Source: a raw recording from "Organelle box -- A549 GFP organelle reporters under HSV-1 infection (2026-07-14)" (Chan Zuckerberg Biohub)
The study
Live A549 human lung adenocarcinoma cells, each well carrying one GFP-tagged organelle marker, are left uninfected or given mCherry-tagged herpes simplex virus 1 (HSV-1) at MOI 3 and imaged on a spinning-disk confocal every 3 h.

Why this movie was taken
It is one field of many (32 infected fields in wells C2 and D2, 18 uninfected in A2 and B2 for this marker), not chosen for what it shows. This is infected well C2. Top left: GFP marker, archived as EDC4 (P-bodies), but the name is doubtful; the pattern matches ATG101 (autophagosome formation sites) on other plates, so two lines may have been swapped. Top right: label-free phase. Bottom left: the virus's mCherry, which fills infected cells. Bottom right: Hoechst (DNA). GFP is a maximum projection that may not span the cells' depth; the other panels are single planes. Seven frames, at 0, 3, 6, 9, 12, 15 and 18 h after virus addition; 0.351 µm per pixel. Fluorescence is shown at gamma 0.7 with fixed contrast; the brightest parts can saturate. No correction for bleaching, drift or focus. Cells can move, divide or detach unseen between frames.

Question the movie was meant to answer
Do the GFP marker's pattern, cell shape, nuclear DNA and viral mCherry signal change after virus addition, and if so when and in which cells?

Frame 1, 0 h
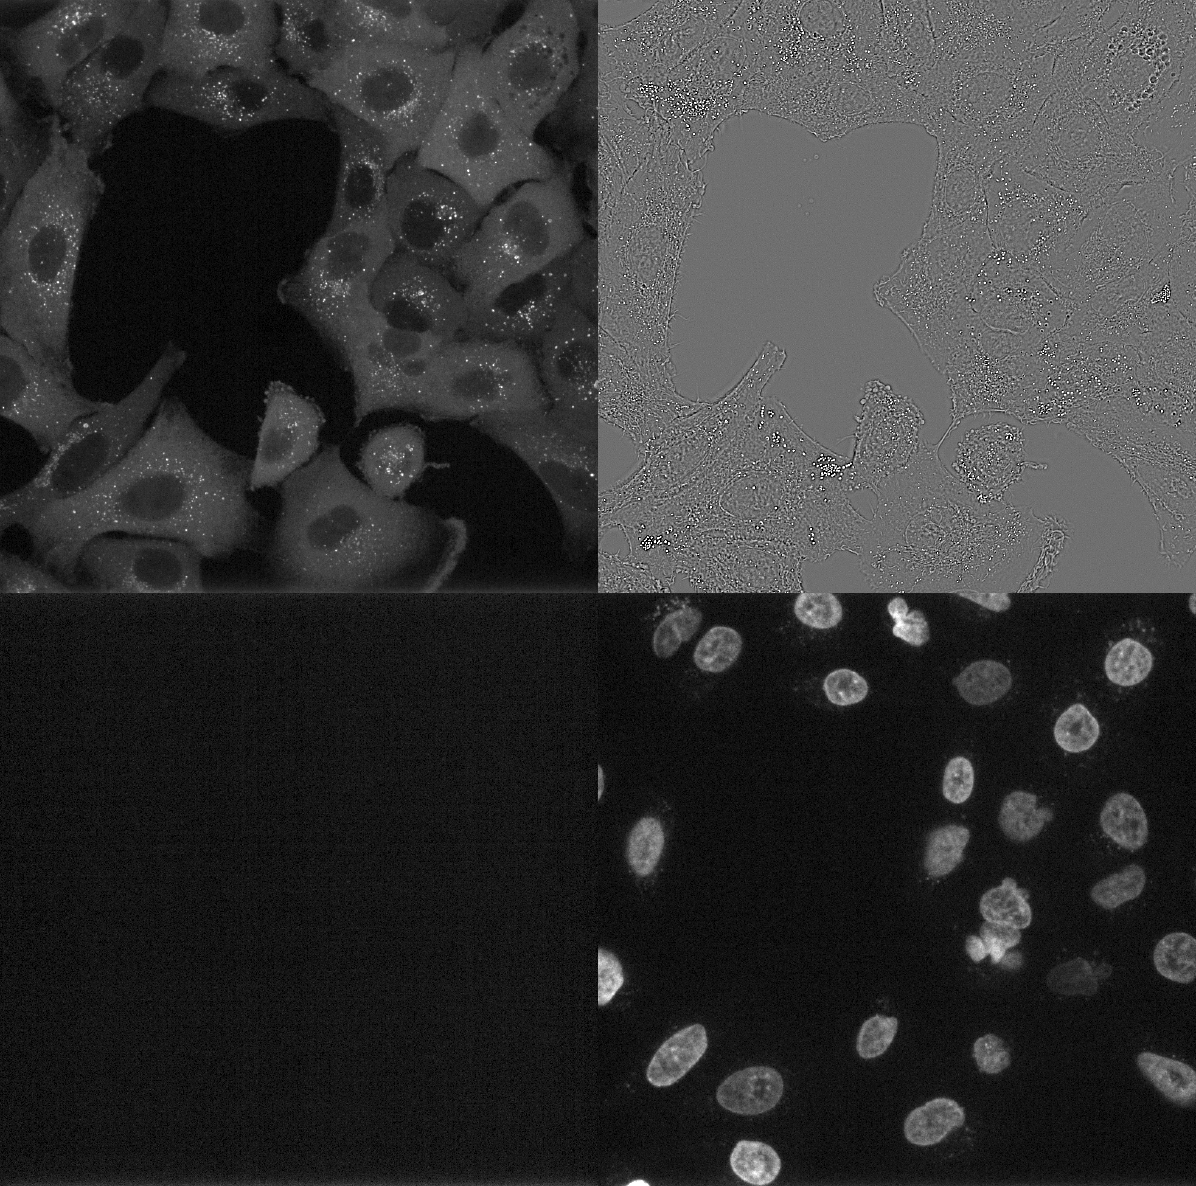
A549 cells, a lung epithelial cancer line, form a patchy, mostly flat sheet around cell-free gaps, and each carries a GFP-tagged marker that is soluble in the cytoplasm and also gathers into puncta. If the marker is EDC4, the puncta are P-bodies, where mRNA is decapped; if it is ATG101, they are sites where the ULK1 complex starts autophagosomes. Their clustering beside the nucleus in many cells does not settle which.

In other work, HSV-1 capsids deliver DNA through nuclear pores, viral genes are expressed in an immediate-early, early, late cascade, replication compartments push host chromatin aside, and viral proteins curb both host mRNA and autophagy. The experiment asks whether these cells show such changes, and when.

At 0 h no cell shows mCherry above background, as expected before viral gene expression; this says nothing about which cells virus has reached. GFP stays largely out of the nuclei, and puncta number and brightness already differ between neighbours. Most nuclei are smooth ovals with finely textured chromatin, but a few are lobed or fragmented, and two compact, ruffled cells sit at the gap edge. These abnormalities therefore predate any infection effect and probably reflect the line's genomic instability, culture stress or recent division.

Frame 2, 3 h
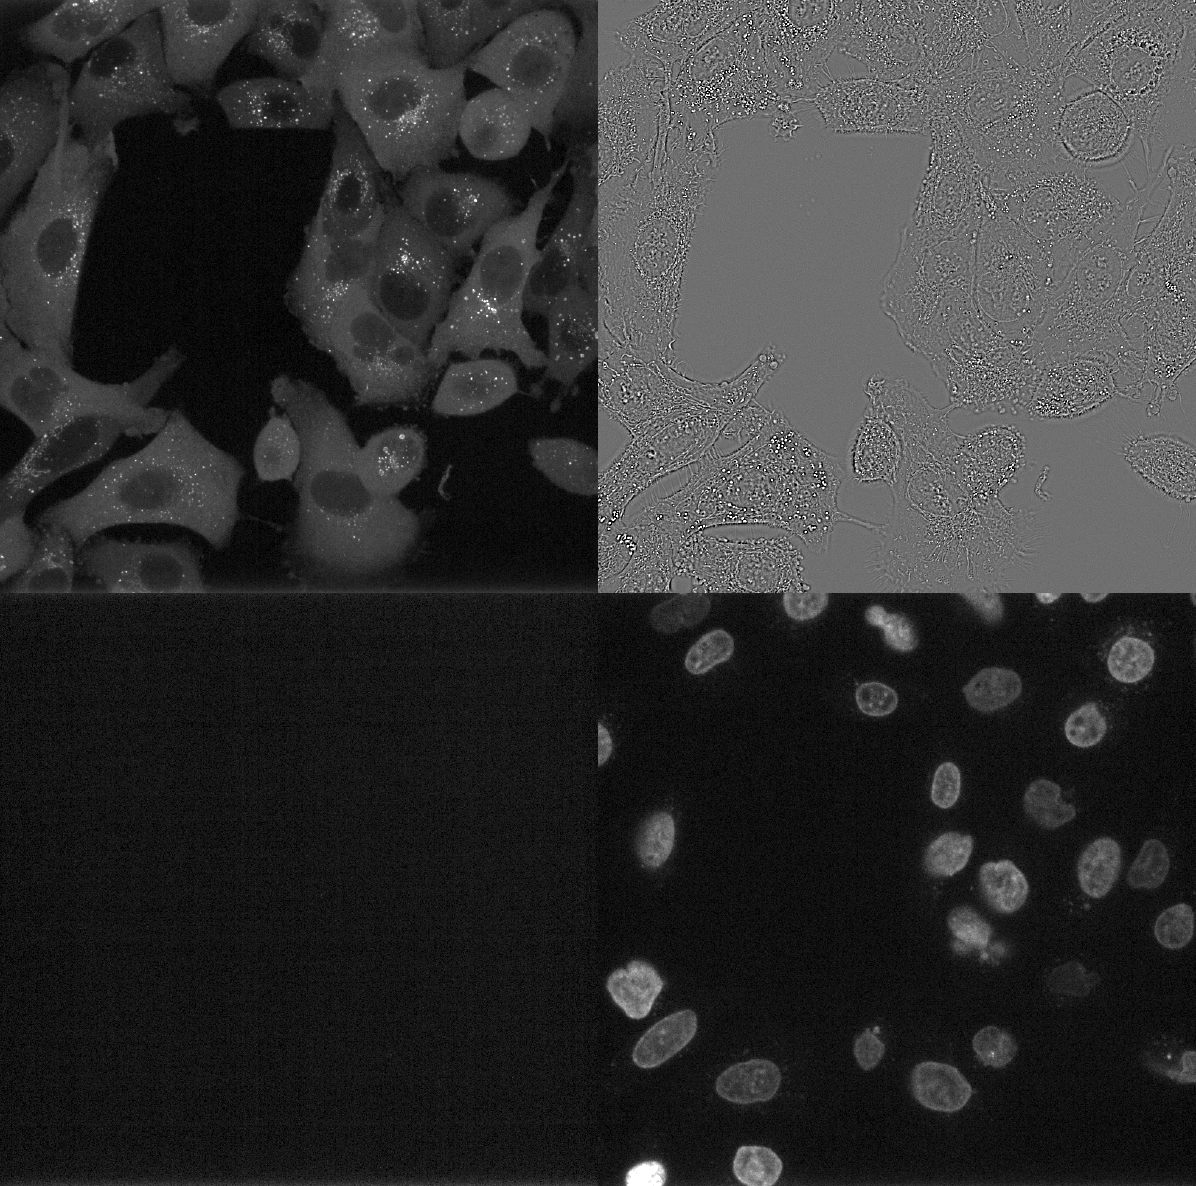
Several cells are losing their grip on neighbours and substrate, before any has visible viral mCherry. On the side away from the large gap, cells that were flat and joined have pulled in: one is now a smooth, compact round cell, another is drawn out into pointed tails, and new spaces separate them. Contraction by actomyosin and loss of adhesion probably drive this. Cells cover slightly less of the field than at 0 h (about 64% against 69%), whereas in two uninfected fields of the same experiment they spread further over these 3 h. That makes ordinary motility or handling stress a weaker explanation and early virus action a likelier one, although no single rounded cell can be called infected from its shape.

A few nuclei, including one beside the large gap, show dark holes and a sharper DNA rim, but these same nuclei already held nucleolus-sized holes at 0 h and their chromatin still fills the interior. The holes are therefore more simply nucleoli than viral displacement. GFP puncta persist in most cells, tightly clustered beside some nuclei but sparse in the newly rounded cell, so the marker shows no shared response yet. Absent mCherry does not exclude infection, since reporter protein must be made and mature.

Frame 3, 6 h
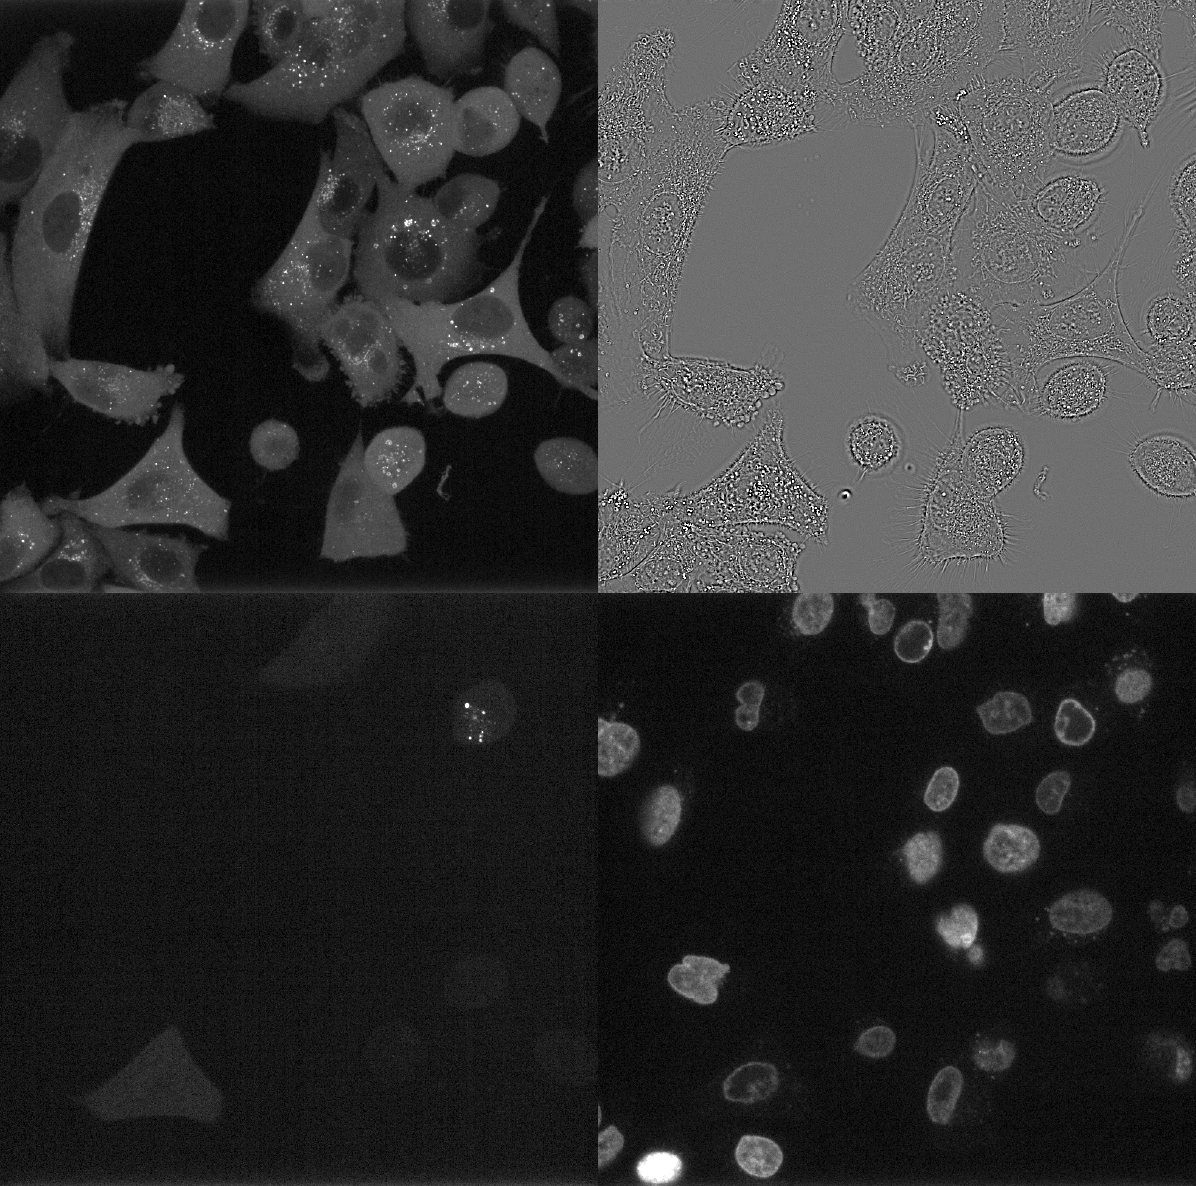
A few cells have now gone well into productive infection. In three of them viral mCherry appears together with displaced host chromatin: in a rounded cell and a large flat cell, Hoechst is confined to a thin rim around an emptied nuclear interior, and in a triangular cell the nucleus is partly cleared. The rounded cell's chromatin still filled its nucleus at 3 h, so this rearrangement took less than 3 h there. Viral replication compartments probably fill that space, though no viral DNA or replication protein is marked; in other work their growth and the move of chromatin to the rim go together (PMC6832731).

The rounded cell's mCherry also forms bright puncta, and most lie inside the emptied nucleus, so they are perhaps nuclear viral assemblies or aggregates; the tagged protein is not stated. Three more rounded or oval cells carry a very faint mCherry signal. Two equally rounded neighbours carry none, so thickness alone does not explain it and viral expression is probably just beginning there.

Rounding and retraction spread further than clear mCherry, leaving spiky retraction fibres. Cells now cover about half the field, while uninfected fields keep filling in, so the retraction goes with infection at the level of the whole field even though shape does not identify an infected cell. GFP puncta remain in the large mCherry cell and in many negative ones, so the marker shows no consistent loss or gain.

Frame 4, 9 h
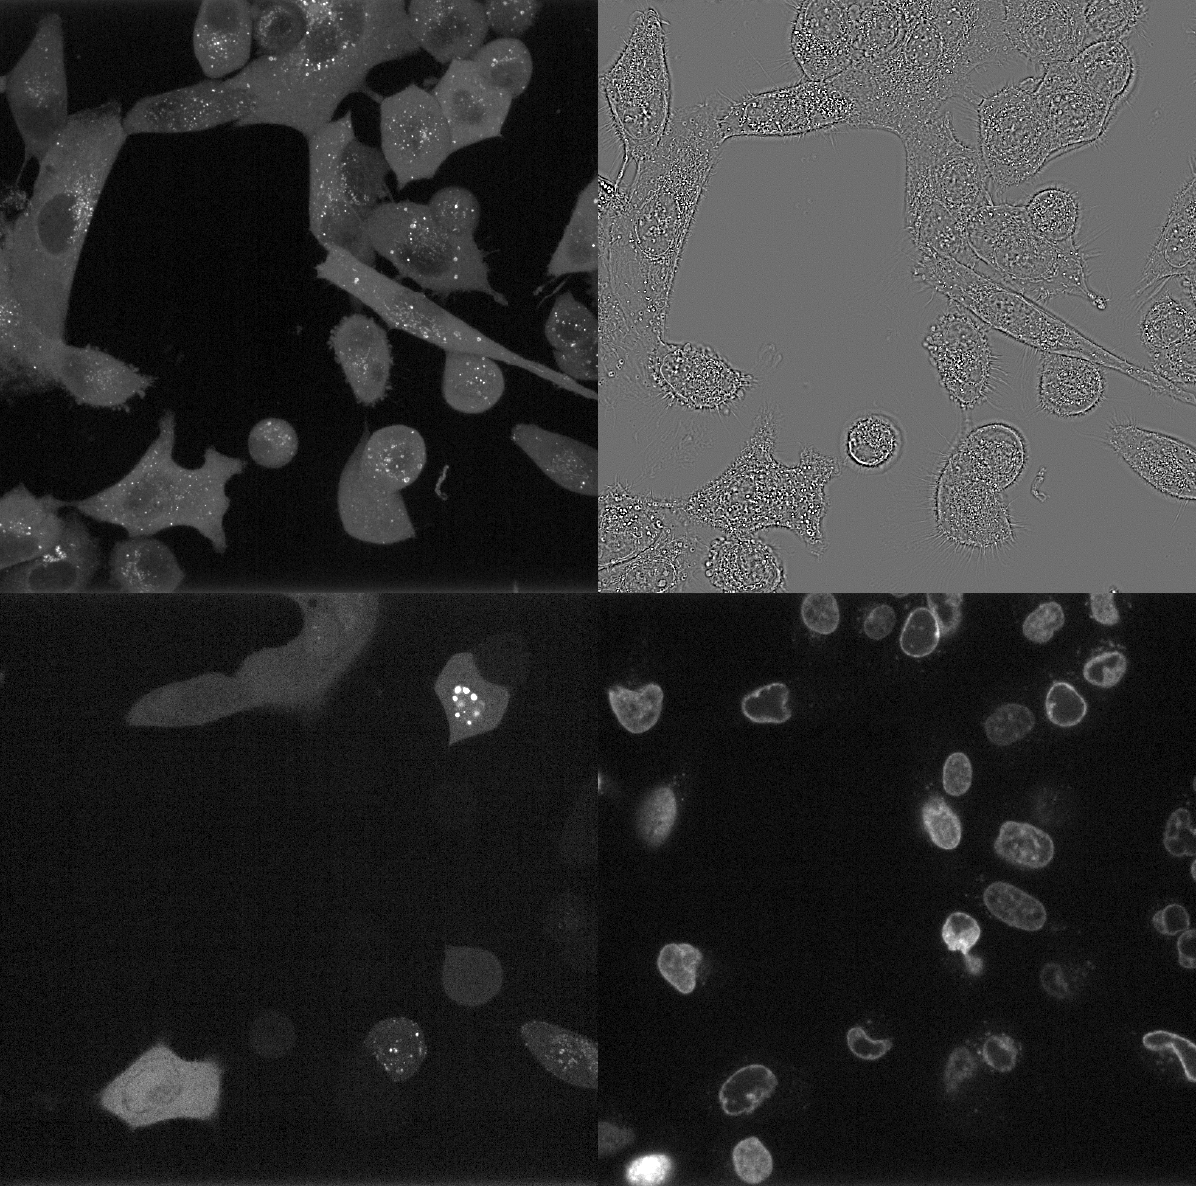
Viral gene expression is now reaching more cells and deepening in those already infected, though not in step. About four in ten nuclei lie in mCherry-positive cells. The triangular cell's mCherry has risen about sixfold as its edges pull in. The once-rounded cell has partly respread, so rounding can reverse even in productive infection; its nuclear puncta are larger, perhaps from growth or merging of viral assemblies. New mCherry puncta appear in one round and one elongated cell that were faint at 6 h, confirming that the faint signal was early infection. In both, fine mCherry spots also bead the cell margin, perhaps viral particles or assemblies near the plasma membrane if the tagged protein is structural. The elongated cell's nucleus is a distorted, emptied rim.

A formerly negative neighbour of the large flat cell, beside the gap, now carries nearly as much mCherry, and its chromatin has become a rim. Their GFP levels still change sharply at a shared border and their mCherry differs slightly, so two separate infected cells in contact are likelier than fusion. In a small cell with bright, lobed DNA near the gap, the nucleus has opened a dark cavity while mCherry is barely above background.

A branched cell without mCherry has become a spindle yet keeps textured chromatin, so shape remains nonspecific for single cells. GFP puncta persist in positive and negative cells.

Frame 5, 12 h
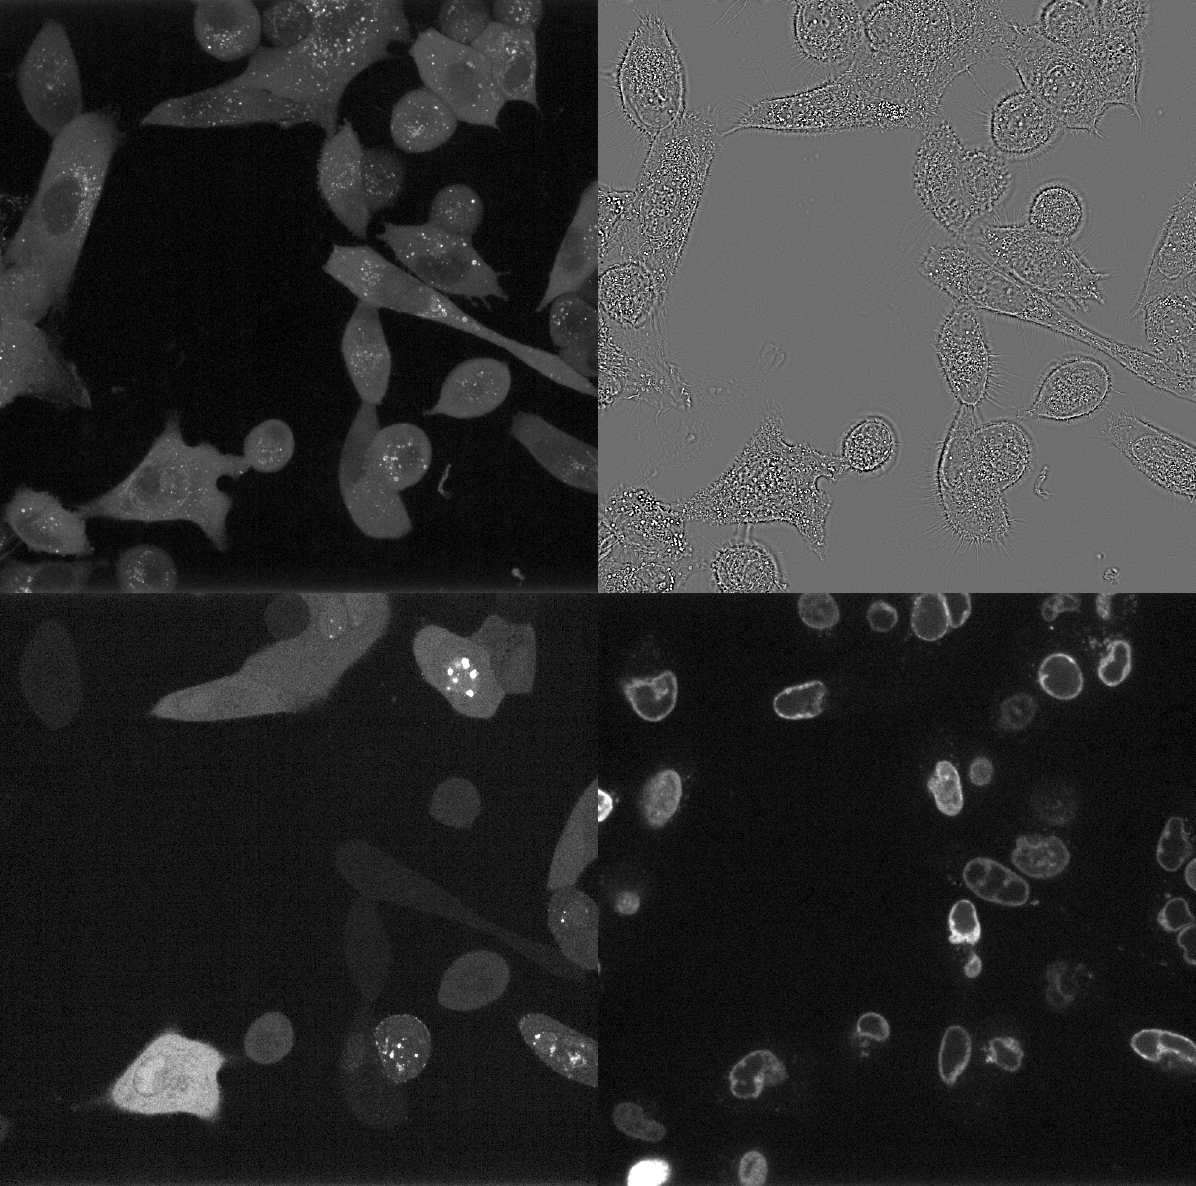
Viral expression now extends through much of the field, the largest step so far: about seven in ten nuclei lie in mCherry-positive cells, up from about four in ten. In the spindle cell and the tapered cell across the gap, chromatin textured at 9 h has become a rim around dark spaces as faint mCherry emerges. In the small elongated cell beneath the spindle, a nuclear cavity that had already opened by 9 h has enlarged, and mCherry now follows. One round cell's dim nucleus has cleared around a central remnant with no detectable mCherry, so chromatin displacement may come first there, though its focal plane has shifted. Expanding viral replication compartments probably drive these changes. Late onset could reflect slower progress after the original inoculum or, perhaps, spread from early cells. The large cell beside the gap still has textured chromatin and no clear mCherry.

Earlier-infected cells make more reporter: the triangular cell brightens again, and the large flat cell gains a few nuclear-region puncta. The round and elongated punctate cells keep their beaded margins and brighten inside.

Cells along the gap have separated further, yet one round mCherry-positive cell has become teardrop-shaped, so shape still does not track infection stage. GFP puncta persist in positive and negative cells, without a shared response.

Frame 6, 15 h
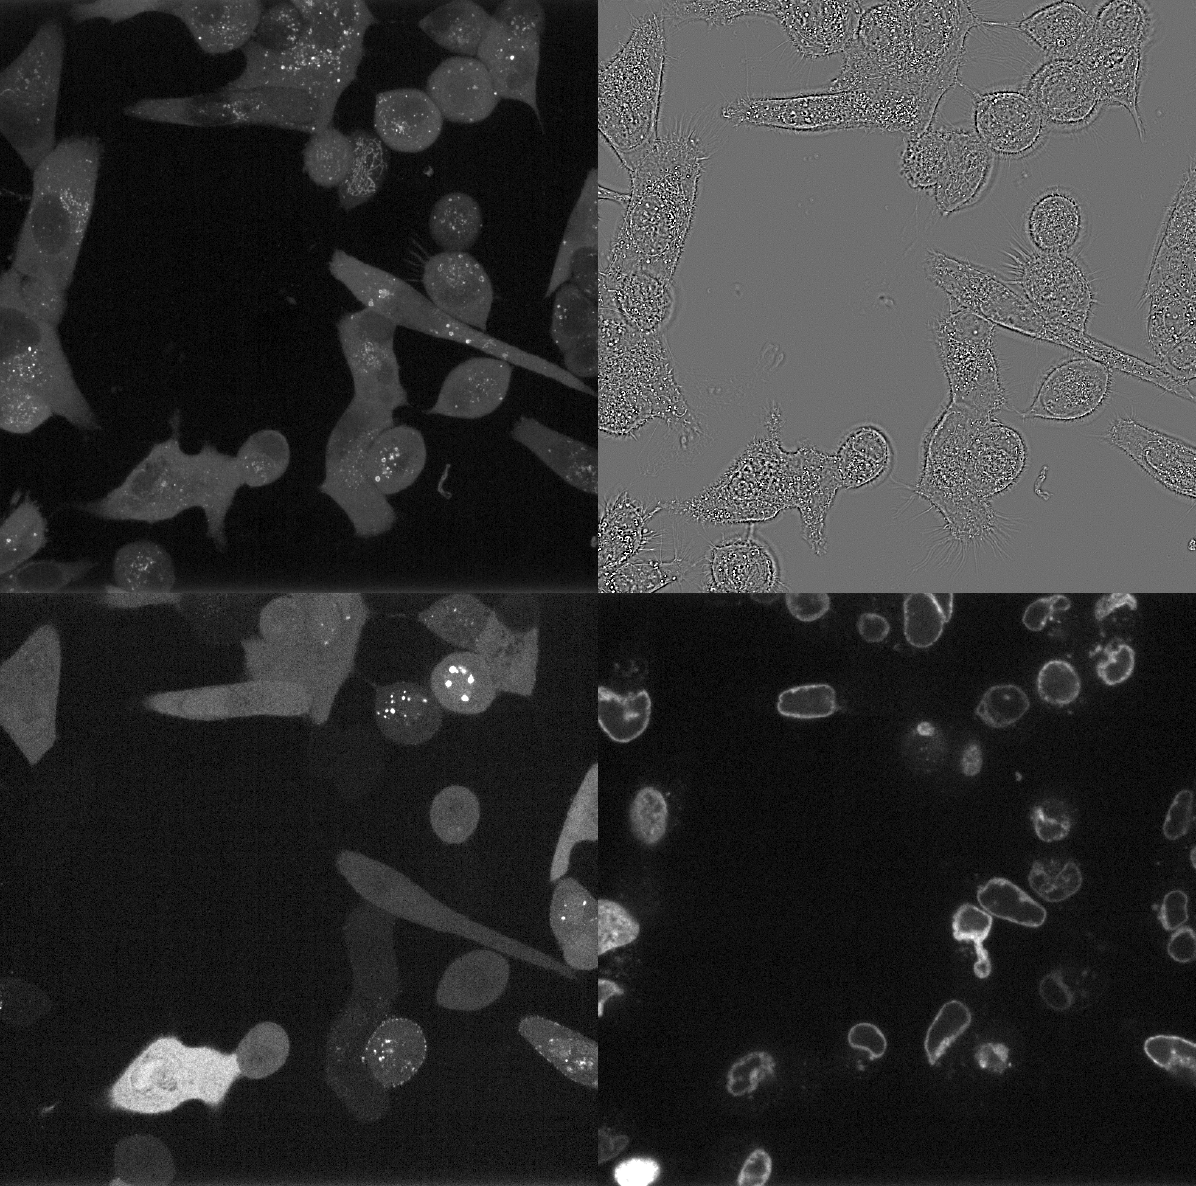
Viral gene expression is recruiting more cells and rising in those that started by 12 h: the spindle and tapered cells now carry three to five times more mCherry. A round cell with no mCherry at 12 h now has bright puncta, mostly within its nuclear outline, over a dim cytoplasm, and its chromatin is a rim. Puncta can therefore form within 3 h of reporter onset; they need not reflect long accumulation. In the two earlier punctate cells, fine mCherry spots still bead the periphery, so this pattern is stable rather than a passing burst.

The once-rounded cell that respread has rounded again, and the branched cell above the spindle has retracted into a ball with open-textured chromatin but no clear mCherry; the retraction fibres around it mark where it had adhered.

Beside the gap, two adjoining cells have shrunk and become lumpy, and one now holds GFP in a thread-like network where it had puncta at 12 h. Their nuclear signals are small, irregular and partly out of focus. Both have mCherry just above background, so early infection is likely; stress or injury is also possible, but nothing here reports death. The threads could be GFP moving onto membranes or filaments.

The large gap-side cell still keeps textured chromatin without clear mCherry. Elsewhere GFP puncta persist.

